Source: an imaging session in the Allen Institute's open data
# VIP interneurons that still answer to familiar pictures

VIP interneurons in mouse visual cortex are reported to stop answering a picture once it has become familiar. They are suppressed when it appears, and they ramp up when it fails to appear. In the mouse described here, most did the opposite. After 20 earlier sessions with the same eight photographs, 34 of 55 VIP cells were still excited by them, typically within a tenth of a second. Only 10 showed a clear ramp when a picture was left out, and that ramp nearly vanished when the mouse stood still.

The two sets of cells also differed in what running did to them. On a blank screen late in the session, running raised the ramping cells but not the picture-driven group as a whole. With a film on the screen, the same running drove that group to more than twice its level among the flashed pictures. In this animal, most VIP cells behaved like visual neurons whose gain is set by locomotion.

## The circuit and the experiment

VIP cells, named for the vasoactive intestinal peptide they make, are inhibitory neurons concentrated in the upper cortical layers. Other work shows that they inhibit somatostatin interneurons, which inhibit both pyramidal cells and the VIP cells themselves. Active VIP cells can therefore release the local network from inhibition. They receive local excitation, feedback from other areas and cholinergic input, and their activity usually rises with running.

A four-month-old male mouse, head-fixed and free to run, watched a photograph flash for 250 ms every 750 ms. It earned water by licking when the photograph changed. On 174 occasions a flash was omitted, and according to its training record these were the first omissions it had ever met. Five minutes of grey screen came before and after the hour-long task, and ten showings of a 30-second film ended the session. For 48 minutes the mouse worked, detecting 98 of 129 changes (76%) and licking on 4 of 19 sham changes, though it cut three quarters of its trials short by licking early. Then it quit and answered none of the last 68 changes, although it still ran in bouts.

The calcium indicator GCaMP6f reported VIP activity about 11 times a second in six planes: 75 and 225 µm deep in primary visual cortex (V1), and 75, 150, 225 and 300 µm deep in the neighbouring lateromedial area (LM). Of 115 detected sources, 55 looked like cell bodies, 17 in V1 and 38 in LM. The others were mostly tangles of fine processes or faint blurs and are left out. Activity is given as the percentage change in fluorescence from baseline (ΔF/F). A response to a flash is the rise from just before its onset to 120–350 ms after, with slow trends removed. Sustained activity keeps those trends and is measured from each cell's quiet level, so its values are higher.

## Most cells are excited by familiar images

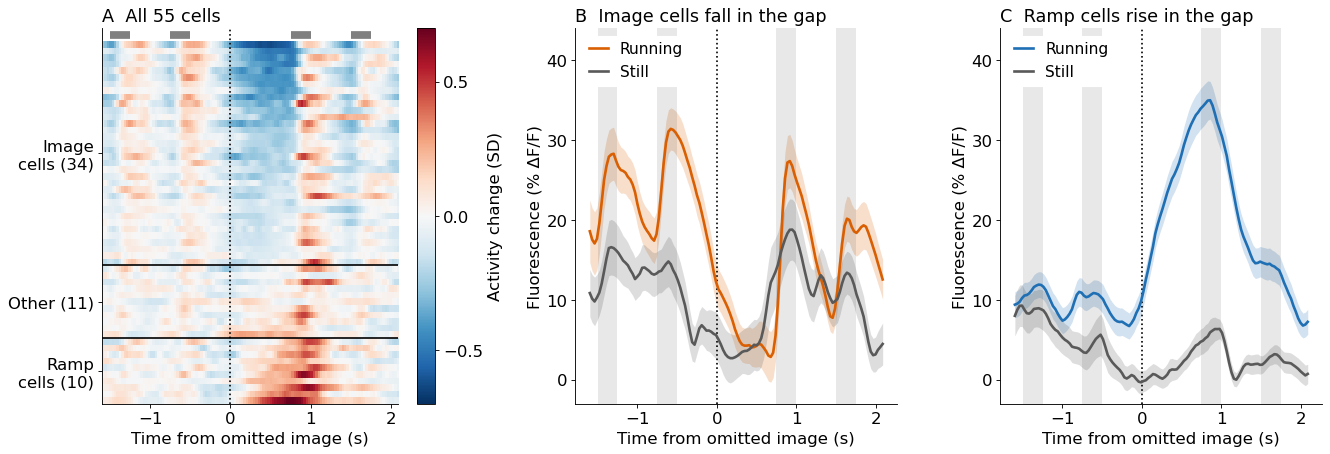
The figure shows activity around an omitted flash, with the delivered flashes marked in grey. Thirty-four cells (62%) rose after a repeated image, and rose more than they did when that image was withheld. Call them image cells. They occurred in every plane and were about equally common in V1 (11 of 17) and LM (23 of 38). Their signal began to climb about 70 ms after image onset and peaked near 200 ms, with a mean response of 9% ΔF/F. When the flash was omitted their signal kept falling, so they were following the picture and not the rhythm. Only six cells were lower after an image than after its omission.

Glow from surrounding tissue does not explain this. The response in a typical cell body was 4.7 times that in its surround, and 27 of the 34 cells kept it even with twice the surround signal removed. Nor was it a passing reaction to the start of the session. During running it was 14% in the first quarter of the flashes and 10–11% in each later quarter.

The response did depend on state: 11% during running and 4% when the mouse was still. With no running or licking at all, only seven image cells showed a reliable rise to repeated images.

This departs from published averages for the same task. Garrett and colleagues (2020, eLife) found VIP cells driven by novel images but suppressed by familiar ones. Najafi and colleagues (2025, iScience) reported strong omission responses at all depths of V1 and LM. Here the mean rise during an omission across all 55 cells was 0 ± 2%, because rising and falling cells cancelled.

The short latency suggests excitation from nearby visually driven pyramidal cells. Why familiarity had not removed it is unknown. One guess is that the mutual inhibition between VIP and somatostatin cells was tipped towards the VIP side in this mouse. Another is that familiarity depends on the setting, since this was the first session of its kind for the animal.

## A minority ramps, and mainly during running

Ten cells (18%) climbed during an omission to a level above that which followed a real flash. Call them ramp cells. A looser criterion admits 15. Their signal started to rise about 0.1 s before the image was due, kept rising through the gap, and turned down about 0.1 s after the next image arrived. The tendency to ramp was a stable property of a cell, correlating at 0.63 between the first and second halves of the omissions. Ramp cells and image cells may be two ends of a continuum, however. Eleven cells fitted neither description, and two LM cells supplied more than half of the mean ramp.

The ramp was 21% ΔF/F over 94 omissions during running and 3% over 48 omissions at rest. All ten cells showed a difference in this direction. It held after the mouse had quit the task, when the ramp was 23% during running, from only about a dozen omissions, and 6% at rest. The ramp thus needed locomotion, or something that accompanies it, more than it needed an animal working for water. Pupil size added nothing once running was known, though the pupil was poorly tracked.

The ramp also needed little experience of omissions. It was already 12% over the first ten omissions met while running, against 22% afterwards, and its growth across the hour was only a trend (p = 0.09). Ramp cells leaned towards the deeper planes, making up 7 of 23 cells at 225–300 µm and 3 of 32 above, but that too is only a trend (p = 0.08).

A simple mechanism would be a steady excitatory drive during running that each image interrupts, perhaps through somatostatin cells. An omission would then let the cell climb towards its blank-screen level without any prediction being involved. The levels are compatible with this. During running among the last 12 minutes of flashes, the sustained activity of ramp cells was 66%. An omission lifted it to about 79%, close to the 82% reached during running on the grey screen that followed. Only six of the ten cells were higher on grey than among the flashes, however, so a timed input cannot be excluded.

## Image cells signal the change, not the decision

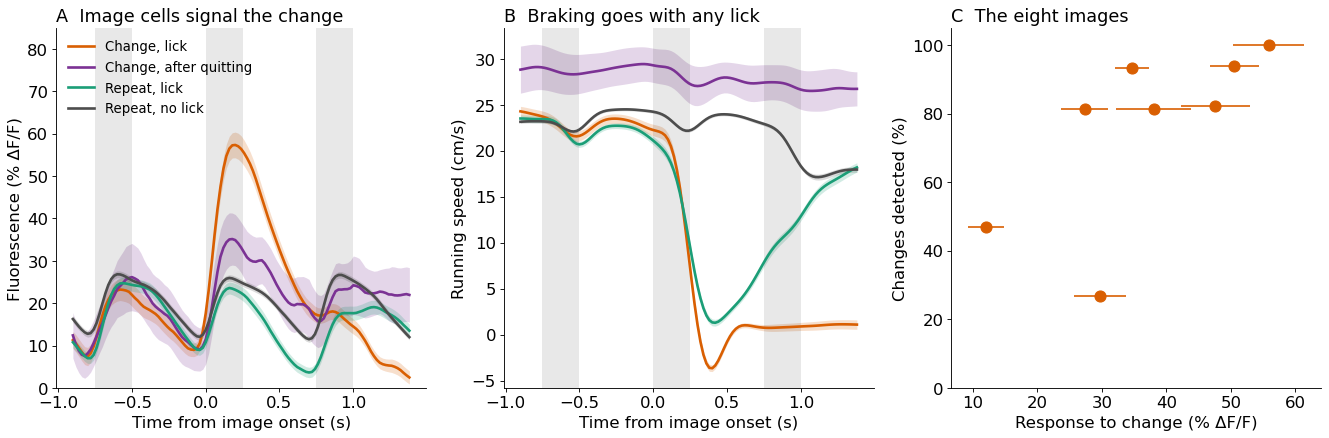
When the photograph changed, image cells responded with 32% ΔF/F, compared with 9% for a repeat. Allowing for the fading signal from the previous flash, that is about 2.6 times as much. Thirty-one of the 34 cells showed the enhancement. It lasted a single flash: during running, the response dropped from 37% at the change to 7% at the first repeat and stayed around 9–12% over the next five.

The mouse's own mistakes separate this signal from the action that followed it. The running animal braked hard before it licked, whether or not the image had changed (panel B), and the brain shifted in both cases. Yet repeats that drew a mistaken lick evoked 11%, the same as repeats that were ignored. Detected changes evoked 42%. Braking, licking and brain movement therefore did not create the change response.

Detected changes did evoke more than missed ones, 42% against 30%, which looks like a correlate of perception. But the difference disappeared when changes to the same photograph were compared (−2 ± 5%, from 26 misses). The mouse detected one photograph every time and another only 27% of the time, and the easier photographs tended to drive the cells harder (panel C; rank correlation 0.83, from only eight images). The hardest photograph still evoked a middling response, so the match is imperfect.

Among changes met while running, the response fell from 39% while the mouse worked to 22% after it quit, even though it then ran faster. The loss was not special to changes. Against a steady baseline, the responses to changes and to repeats both fell by about a third, so the cells had become less responsive to pictures in general. This rests on 19 late changes, and quitting cannot be separated from satiety or elapsed time.

The likeliest source of the change signal is adaptation specific to each image. A new photograph would recruit a rested set of excitatory inputs, which weaken after one flash.

## Running drives the majority hardest when there is something to see

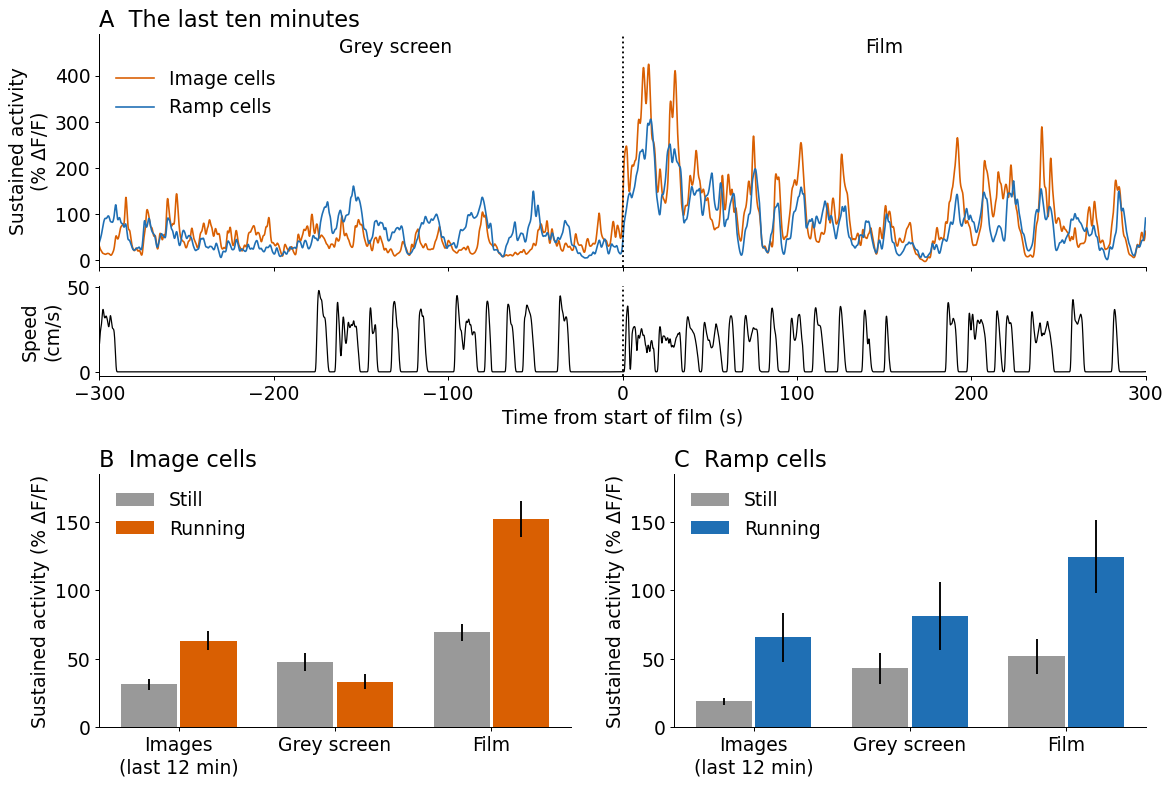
During the last 12 minutes of flashes, running doubled the sustained activity of image cells, from 32% to 63% ΔF/F. On the grey screen that followed, the mouse ran about ten vigorous bouts and the group did not follow. It averaged 48% at rest and 33% during running, a drop that is not itself reliable (p = 0.08) and owes much to high activity during one two-minute rest. Ramp cells did follow, rising from 43% to 82%, with 8 of the 10 increasing. Part of this contrast may be a matter of depth. Running on grey raised 9 of the 12 image cells at 225–300 µm, where most ramp cells also lay, but only 5 of the 22 shallower ones.

Then the film began. Image cells averaged 69% at rest and 152% during running, and all 34 were more active during running. Ramp cells rose too, from 52% to 125%. Of all 55 cells, 54 were more active when the mouse ran during the film than when it ran during the grey screen. It ran no faster during the film (25 against 29 cm/s), and the brain moved no more. The first showing drove image cells hardest, to about 260% during running, but later showings still gave 105–155%.

For image cells, then, vision and locomotion combined more than additively. Their failure to follow running on grey is unexpected. Pakan and colleagues (2016, eLife) found that most VIP cells respond to locomotion even in darkness, and Dipoppa and colleagues (2018, Neuron) found the same on a grey screen. It may be particular to the end of this session, because on the opening grey screen most image cells did dip when the mouse paused, though those pauses added up to only 12 seconds. Nor did the cells need pictures to be active: at rest, 26 of the 34 were more active on the late grey screen than among the preceding flashes.

A plausible mechanism is that running makes image cells more excitable, perhaps through acetylcholine, but also recruits inhibition, so that the net effect depends on visual input. The film might be so effective because it moves, because it never lets inputs adapt, or because it was less familiar. Millman and colleagues (2020, eLife) found that VIP cells respond strongly to low-contrast front-to-back motion, although other directions and contrasts suppress them. This session cannot tell these explanations apart.

## Neighbours fluctuate together, with or without a stimulus

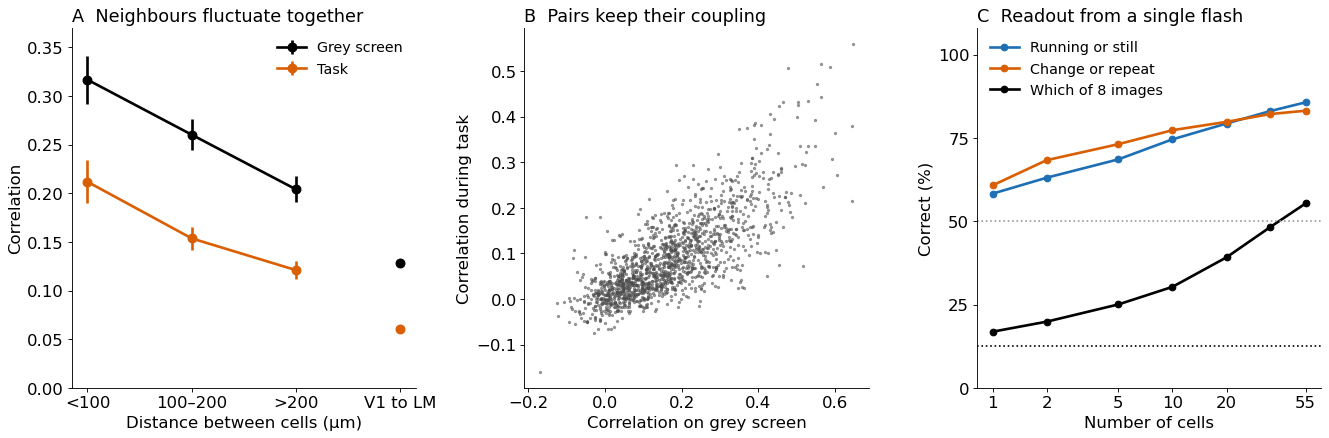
On the grey screen, the cells shared fluctuations that running, pupil size and brain movement did not account for. The sharing was partly local (panel A). Within a plane, cells less than 100 µm apart correlated at 0.32, cells 100–200 µm apart at 0.26, and more distant cells at 0.20. Pairs spanning V1 and LM correlated at 0.13. Within an area, correlation also fell with separation in depth, from 0.25 in the same plane to 0.10 across 225 µm. No pair of cell bodies looked like a single cell seen in two planes.

The same partnerships persisted in the task. With the average image responses removed, a pair's correlation during the task closely followed its correlation on the grey screen (rank correlation 0.76, against 0.24 when cells were shuffled within their planes; panel B). The cells that took most part in the main spontaneous fluctuation also tended to respond most to images (0.50). Image cells correlated with each other at 0.23 on the grey screen, but with ramp cells at only 0.10. Ramp cells correlated with one another at just 0.11, so they did not form a second tight ensemble.

Some of this could be shared background light. Removing everything a cell had in common with its surround, a harsh test that also removes real shared activity, halved the correlations. It left a weaker distance gradient, from 0.16 to 0.09, and a match of 0.47 between grey screen and task.

Within a plane, cells that fluctuated together on the grey screen also tended to prefer the same photographs (rank correlation 0.3, p = 0.001), even allowing for the distance between them. Between planes there was no reliable relation (about 0.1). The pattern suggests that neighbouring image cells share local excitation that is active with or without pictures and shapes their preferences, on top of a weaker input shared between areas. Direct connections among VIP cells could also contribute.

## A few cells report a change, but identity takes many

Image cells were broadly tuned, the median cell responding to six of the eight photographs. Their preferences were nonetheless real. Across all 55 cells, the profile over the eight images reproduced between separate halves of the data with a median correlation of 0.86. Preferences were somewhat alike within a plane (0.24) and essentially unrelated between V1 and LM (0.03), perhaps because the two sites viewed different parts of the pictures.

On flashes held out from training, a linear readout of ten random cells told a change from a repeat 77% of the time, and running from rest 75% of the time, where chance is 50% (panel C). All 55 cells raised these figures only to 83% and 86%. The mouse's movements also gave changes away, but the cells did about as well when only flashes that drew a lick were compared.

Naming the photograph, where chance is 12.5%, went from 17% with one cell to 30% with ten and 55% with all 55, and was still improving. It reached about 70% when the sustained activity that builds over repeats of a photograph was included. It was much more accurate during running than at rest, even with equal numbers of flashes to learn from. Running, eye and brain movements alone named the photograph only 14% of the time.

Change and running are thus carried redundantly, as expected of signals that reach most cells, whereas identity is spread across differences between cells. Those differences would arise if each VIP cell pooled a broad but uneven sample of tuned pyramidal neighbours.

## What this adds

This is one session in one mouse, seen through a calcium signal that favours active cells and reports inhibition poorly. Somatostatin and pyramidal cells were not recorded, so every mechanism above is an inference.

The session does show that long familiarity need not turn the VIP population into a reporter of omissions. A visually driven majority and a ramping minority can coexist in the same fields, and running strengthens both. If they disinhibit their targets as VIP cells are known to do, the majority would favour the moment when a running animal sees something change, and the minority the moments when the scene goes blank. Inhibitory subtypes defined by gene expression differ in how they follow behavioural state (Bugeon and colleagues, 2022, Nature). Whether these two behaviours belong to different subtypes, or to one type with different inputs, remains open.

